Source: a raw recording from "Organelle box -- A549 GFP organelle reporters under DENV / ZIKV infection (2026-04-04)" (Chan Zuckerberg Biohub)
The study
Live human A549 lung adenocarcinoma cells, each well carrying one GFP-tagged organelle marker, were imaged in 3D every 6 h on a spinning-disk confocal under three conditions: uninfected, Dengue-virus-infected and Zika-virus-infected. For this marker there is one well per condition, with nine fields each.

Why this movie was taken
It is one field of the uninfected control well (D1), for comparison with the infected wells D2 and D3. No virus is stated for this well. Left panel: GFP-tagged EDC4, a marker for P-bodies, as the archive's maximum projection, which may not span the whole cell depth; gamma 0.7, fixed contrast, and the brightest parts can saturate. Right panel: label-free phase of the same field, one plane, reconstructed from brightfield. Scale 0.352 µm per pixel. There are only five frames, at 0, 6, 12, 18 and 24 h after the first; filming began a few hours after virus was added to the infected wells. Cells can move, divide or detach unseen between frames. Bleaching, drift and focus are uncorrected. Nuclei and membranes have no channel of their own here. The field was not chosen for what it shows and may be uneventful.

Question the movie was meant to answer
Without infection, do the EDC4-GFP signal and its distribution, and the number, shape and arrangement of the cells, change over 24 h, and if so how?

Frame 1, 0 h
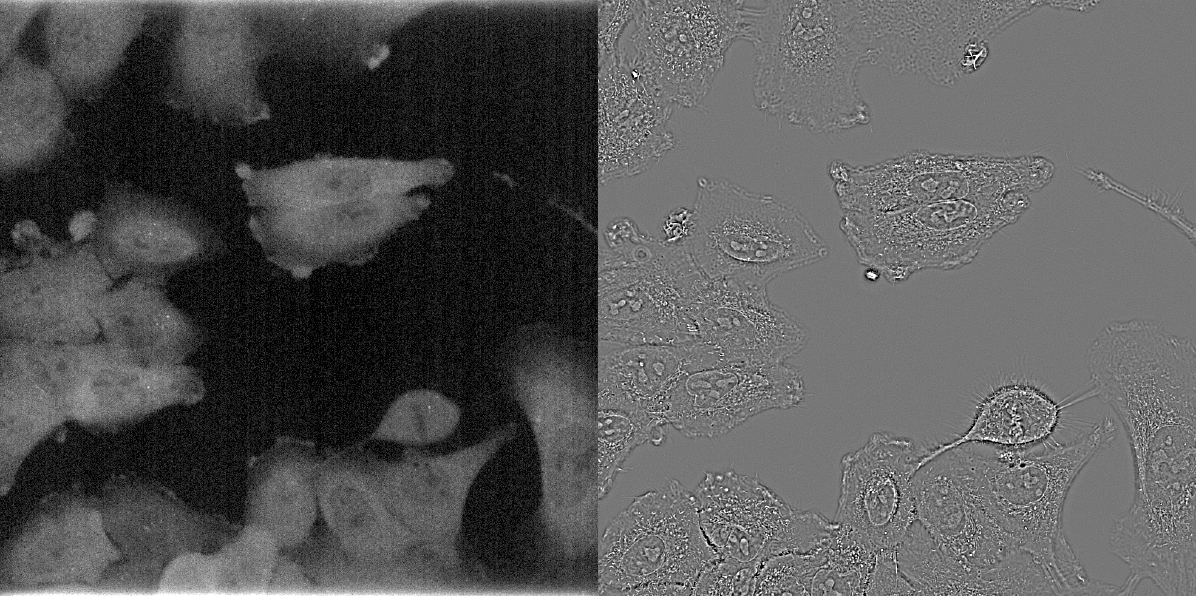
These A549 cells are adherent, motile lung carcinoma cells that spread, crawl and divide to fill open substrate. EDC4 is a scaffold of the mRNA decapping machinery: it gathers the decapping enzyme DCP2 and its regulators (PMC13103063). P-bodies are condensates of translationally repressed mRNA and decay proteins, and in other work most of their components exchange with the cytosol, though not equally (PMC3534667). Their number and size vary with stress, translation and the cell cycle. Dengue and West Nile viruses are reported to reduce P-body formation (PMC4974515), so this uninfected well shows how much EDC4 and the cells change by themselves over 24 h.

At the start, most EDC4-GFP is in the dispersed pool. It fills the cytoplasm, is somewhat weaker in many nuclei and is weakest in the nucleoli. About ten small puncta, probably P-bodies, stand out clearly, and many of them cluster in a few cells of one island, so condensation differs between cells. Brightness also differs between neighbours, through expression level or cell thickness.

The cells form loose islands with wide cell-free gaps, about 44% of the field, leaving room to migrate and proliferate. Most are flat, with prominent nucleoli typical of interphase. A two-cell group sits alone in the central gap, with small blunt protrusions at its edges. Below it, a rounded cell held by fine retraction fibres has a dark bar across its GFP, matched by a plate in phase, so it is probably in metaphase with chromosomes excluding EDC4, although no DNA marker confirms this. It still contains at least one bright punctum.

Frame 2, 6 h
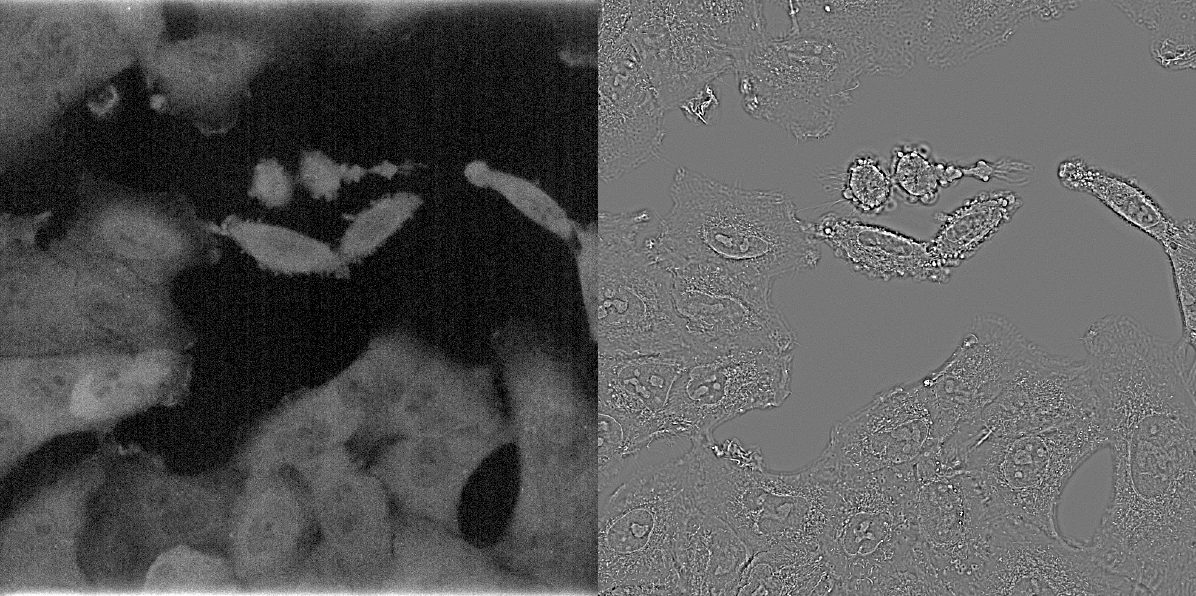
The lower island has spread into open substrate while the central group has been remodelled. Where the rounded cell sat at 0 h there are now only flat interphase cells with nucleoli, so it probably finished mitosis and its daughters respread among their neighbours, which fits the metaphase reading, though the division itself fell between frames. The island's front has advanced and met the tall cell beside it, enclosing an oval gap.

In the central gap, four compact cells replace the flat pair: two contracted spindles touching at their tips, and two small, round, blebbing cells, one trailing a beaded retraction tail. The spindles have outlined nuclei, so they are contracted interphase cells, although their margins bleb too. Both original cells may have divided, but immigration is possible, and the blebbing pair could be newly divided or dying. They still hold GFP, so they have not lysed. Another spindle cell now extends in from the far side, where only a thin process reached at 0 h.

EDC4 remains mostly dispersed, with sparse puncta about as numerous as before, so these shape changes bring no obvious P-body assembly. The compact cells are no brighter than the flat pair was at 0 h, so rounding has not visibly concentrated EDC4.

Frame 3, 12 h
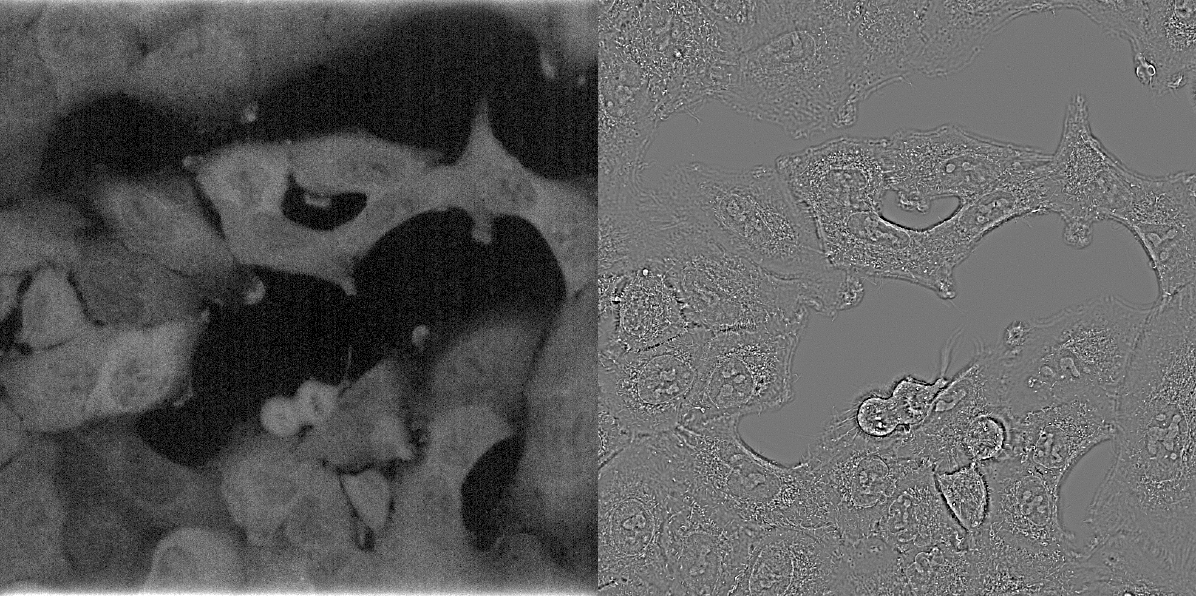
The central group has respread and bridged the gap. Four flat cells with nucleoli now ring a small opening where two spindles and two blebbing cells sat at 6 h. The blebbing pair therefore probably survived as newly divided cells, which weakens the dying reading, although cells could have been exchanged between frames. The ring has joined the spindle cell from the far side, which has flattened and extends a pointed protrusion into open substrate, so the single large gap is now divided.

On the lower island's edge, a cell is caught dividing. It is pinched into two round lobes beside fine retraction fibres, and each lobe carries a bar in phase and weaker EDC4-GFP at that bar. The bars lie across the long axis about 13 µm apart, as expected of separated chromosome sets in telophase while the cleavage furrow closes, although no DNA marker confirms this. Two other compact cells nearby could be a second pair or simply contracted cells.

EDC4 stays mostly dispersed, and clear puncta are now scarcer: about two stand out strongly, against about eight at 0 and 6 h, although cells cover more of the field. The central cells are on average only slightly dimmer than their compact predecessors, and one flat cell is just as bright, so flattening changed the projected signal little.

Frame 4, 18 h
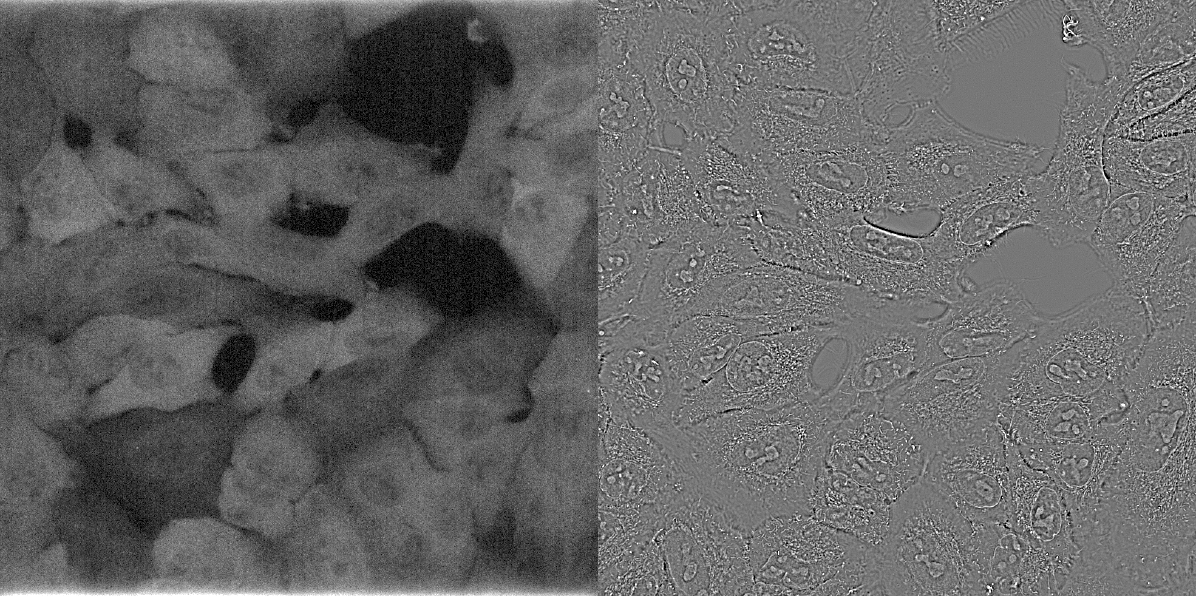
The separate islands have joined into an almost continuous epithelial-like sheet, through spreading and migration into free substrate plus some added daughters. Cell-free substrate has fallen from about 22% to 6% of the field, the largest drop so far. The central ring now abuts cells on both sides, but its opening has shrunk by only about a quarter. The oval gap beside the tall cell has closed, and the main gaps survive only as small holes and two larger openings. The cell that pointed into open substrate has broadened toward the far bank. One edge of the remaining upper gap bears a fringe of fine fibres, probably retraction fibres, so some margins may also pull back.

The dividing pair is gone, and flat, nucleolated cells occupy that area. This fits daughters that finished division and respread, though identity is uncertain across 6 h. No clearly rounded mitotic cell is visible now.

EDC4 remains dispersed and weaker in many nuclei. Crowding brings no P-body assembly; only one or two clear puncta are left in the much larger cell area. A broad cell holds less than half the signal of its brighter neighbours, which could reflect lower expression as well as thinness.

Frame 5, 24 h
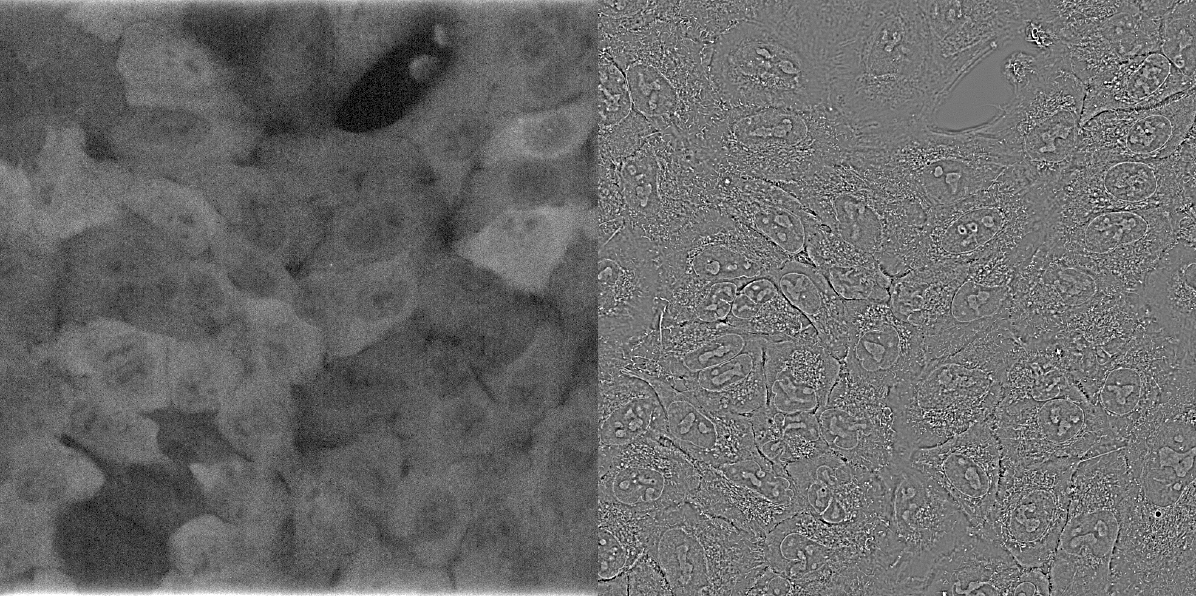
The A549 sheet has become almost confluent. Cells have spread and met across the opening in the old central ring, the small holes and the larger opening beside the ring, leaving one narrow gap about 30 µm long. That gap has narrowed from several sides, and a broad, thin cell lies along the formerly fringed bank, so any retraction suspected there at 18 h did not stop closure. Two small, granular rounded bodies at its edge retain some GFP; they are probably dying cells or fragments, though one similar body was already nearby.

Nuclei are more closely packed. By eye there are a little over 50 in the field, against about 40 at 18 h and about 20 at 0 h. A549 cells divide about every 21 h in other work (PMC4964947), so proliferation could supply most of this rise, with immigration probably adding to it; the split cannot be measured at 6 h spacing. No clear mitotic figure is visible.

EDC4-GFP stays mostly dispersed and lower in nucleoli; one punctum stands well above the noise and is probably a P-body, and few others can be told from noise. Bright and dim cells abut within the flat sheet, about threefold apart, strengthening the case for unequal expression. Over 24 h, then, growth and crowding changed cell arrangement strongly, while dispersed EDC4 held steady and clear puncta became rarer.

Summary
A549 cells hold EDC4, a scaffold of the mRNA decapping machinery, in two pools: dispersed in the cytosol and condensed in P-bodies. Here the dispersed pool dominated throughout, while the culture reorganised around it. At 0 h, loose islands faced wide gaps, about ten clear puncta marked a few cells, and one rounded cell carried a GFP-poor bar that was probably a metaphase plate. By 6 h that area held only flat interphase cells, and the central pair had given way to two contracted spindles and two blebbing round cells. At 12 h, four flat cells ringed a small opening there, so rounding and contraction were probably phases of division and respreading, not death. Another cell was caught at 12 h in probable telophase, pinched in two with a bar in each lobe; flat cells had replaced it by 18 h, when the islands had merged into a sheet with holes. By 24 h spreading, migration and probably proliferation had closed all but one narrow gap, nuclei were packed more tightly, and clear EDC4 puncta had become rare.

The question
The movie answers this partly. Cell arrangement clearly changed: cell-free substrate fell from about 44% through 36, 22 and 6 to 1% of the field, with the largest drop between 12 and 18 h. Nuclei counted by eye rose from about 20 to a little over 50. At the roughly 21 h cycle reported for A549 cells (PMC4964947), division could supply most of that, but divisions and immigration cannot be separated at 6 h spacing. Shape changed reversibly, from flat to compact and back (0, 6 and 12 h). EDC4-GFP stayed dispersed, and its typical level in cells did not fall, so bleaching was not evident. Strong puncta fell from about eight at 0 and 6 h to one or two from 12 h on, while cell area rose. Artificial spots added to each frame were recovered equally well, so lost detection sensitivity is unlikely, but numbers are small and the projection may miss some depth. Three other fields of this well showed no consistent loss over the 24 h, so the decline is local, not a property of uninfected cells in general. Brightness between cells still mixes expression and thickness.

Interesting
1. The probable metaphase cell at 0 h kept at least one bright punctum, although P-bodies are reported to disassemble in mitosis (PMC3534667). A P-body may persist, or this may be another aggregate. Confidence is low. Image every few minutes with a DNA dye, and co-stain DCP1A or DDX6.

2. The two adjoining cells at 0 h may be sisters that divided within one 6 h interval, giving the four compact cells at 6 h. This would suggest inherited cell-cycle timing. Confidence is low to moderate, because cells could have migrated in. Track lineages at 5–10 min intervals with a nuclear or FUCCI marker.

3. Bright and very dim cells, about threefold apart, abut in the flat sheet at 24 h. Unequal tagged-EDC4 expression is moderately likely, perhaps from a mixed population. In a neighbouring field of this well a persistently dim cell carries many bright puncta, so low total signal need not mean few P-bodies, and such cells could skew comparisons with infected wells. Compare single-cell clones, measure volume with a cytosolic dye, and stain total EDC4.

4. Clear puncta became rarer here as the gaps filled. Puncta-bearing cells may have left, divided or dissolved their P-bodies. Confidence is low. Follow puncta per tracked cell at fixed densities, using full-depth stacks.

